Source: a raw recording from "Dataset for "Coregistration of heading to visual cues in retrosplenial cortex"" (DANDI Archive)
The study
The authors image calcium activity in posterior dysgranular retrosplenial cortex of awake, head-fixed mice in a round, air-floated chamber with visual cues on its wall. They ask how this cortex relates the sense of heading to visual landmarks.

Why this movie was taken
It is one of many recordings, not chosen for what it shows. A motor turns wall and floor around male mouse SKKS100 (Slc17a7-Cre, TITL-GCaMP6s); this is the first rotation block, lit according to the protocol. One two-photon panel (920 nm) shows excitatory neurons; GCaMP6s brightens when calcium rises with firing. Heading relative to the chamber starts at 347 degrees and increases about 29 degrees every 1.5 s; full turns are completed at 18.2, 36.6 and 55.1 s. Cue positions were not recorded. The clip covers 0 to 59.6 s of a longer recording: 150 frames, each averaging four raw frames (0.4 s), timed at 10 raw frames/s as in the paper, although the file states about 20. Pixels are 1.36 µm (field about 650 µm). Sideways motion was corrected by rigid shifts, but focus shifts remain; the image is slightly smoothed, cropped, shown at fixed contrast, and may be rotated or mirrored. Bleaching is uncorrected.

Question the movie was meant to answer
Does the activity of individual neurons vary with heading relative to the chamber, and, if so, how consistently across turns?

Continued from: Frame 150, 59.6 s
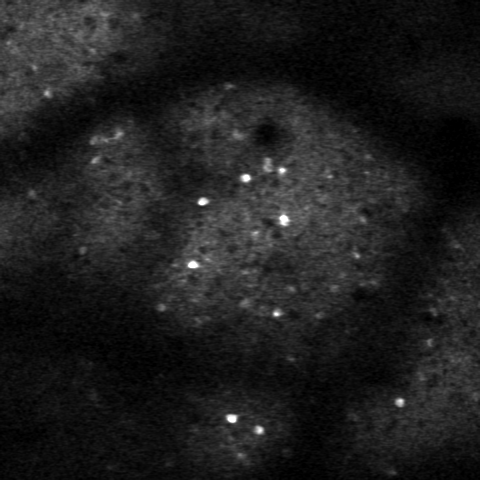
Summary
Excitatory retrosplenial neurons admit calcium when they fire, and GCaMP6s then brightens quickly and fades over a second or more. With the head fixed, any sense of heading must come from visual cues or the moving floor. Activity stayed sparse but kept changing membership. In the first turn (0–18 s) neurons lit and faded in sequence: two central neighbours 55 µm apart and the lower-patch cell by 4.4 s, mid-patch cells by 9.6 s, then the cell toward the central shadow by 15.6 s.

In the second turn (18–37 s) part of that order returned: the second of the 55 µm neighbours, a cell across the central shadow and a corner-patch cell were again bright past north. But several cells, including the lower-patch one, now stayed bright through most headings, and the first-turn mid-patch pair did not return. In the third turn and after (37–59.6 s) the second neighbour rose again near 40 s, while other cells kept changing order. Staggered, opposite changes in nearby cells indicate firing, while shared changes, as at 0.4, 20, 36 and 40 s, probably include focus shifts.

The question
The movie answers partly. Individual activity clearly varies while heading changes, but consistency across turns is weak. The best candidate is the second 55 µm neighbour, which rose near 42–50, 47 and 47–55 degrees in the three turns (2.8, 21.2, 40.0 s) and began a weak rise again near 60–75. It also brightened near 185–226 degrees in the first and third turns. It was picked afterwards from about a hundred cells, so chance is not excluded. The partner was dim at some point between 20 and 110 degrees in each turn, but not at the end. The small gap-side neighbour is not tuned: it lit near 217, 281, 16, 140–165, 234, 195 and 60 degrees.

Across about 110 measured cells, activity at the same heading in different turns correlated only at about 0.10, barely above misaligned turns. Removing brightness and texture changes shared by the tissue lowered this to 0.03, no better than misalignment. That correction may also remove some neural signal. The same measurement did find repeatable structure in a companion recording from another mouse. Three turns with saturation and focus shifts cannot exclude broad tuning.

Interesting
1. The active set turned over slowly. Corner-patch and cross-shadow cells bright in the first seconds were lost, while the lower-patch cell and the one toward the central shadow lit and persisted for tens of seconds. Fine tissue texture also changed steadily, so slow focus drift probably contributes. Yet the first brightest compact cell and the low central cell returned at about 54 and 59 s, which fits real silence better than lasting loss from the plane. Confidence is moderate. Test with longer recordings, pupil and running measurements, and a calcium-independent marker.

2. The gap-side neuron appears to be two abutting bodies that brighten partly independently (compare 9.6, 11.6 and 31.6 s). They could be adjacent cells with different inputs, or one structure cut at different depths. Confidence is low to moderate. Test with a fine depth stack and separate traces.

3. The second 55 µm neighbour's two active ranges in the first and third turns, roughly 150 degrees apart, could mean two preferred directions. In other work, some dysgranular retrosplenial neurons in rats reverse or double their preferred direction in two opposed, visually repeated compartments [PMC6055052]. Confidence is low, since the second range was missing in the middle turn. Test with many turns, rotated or removed cues, and darkness.

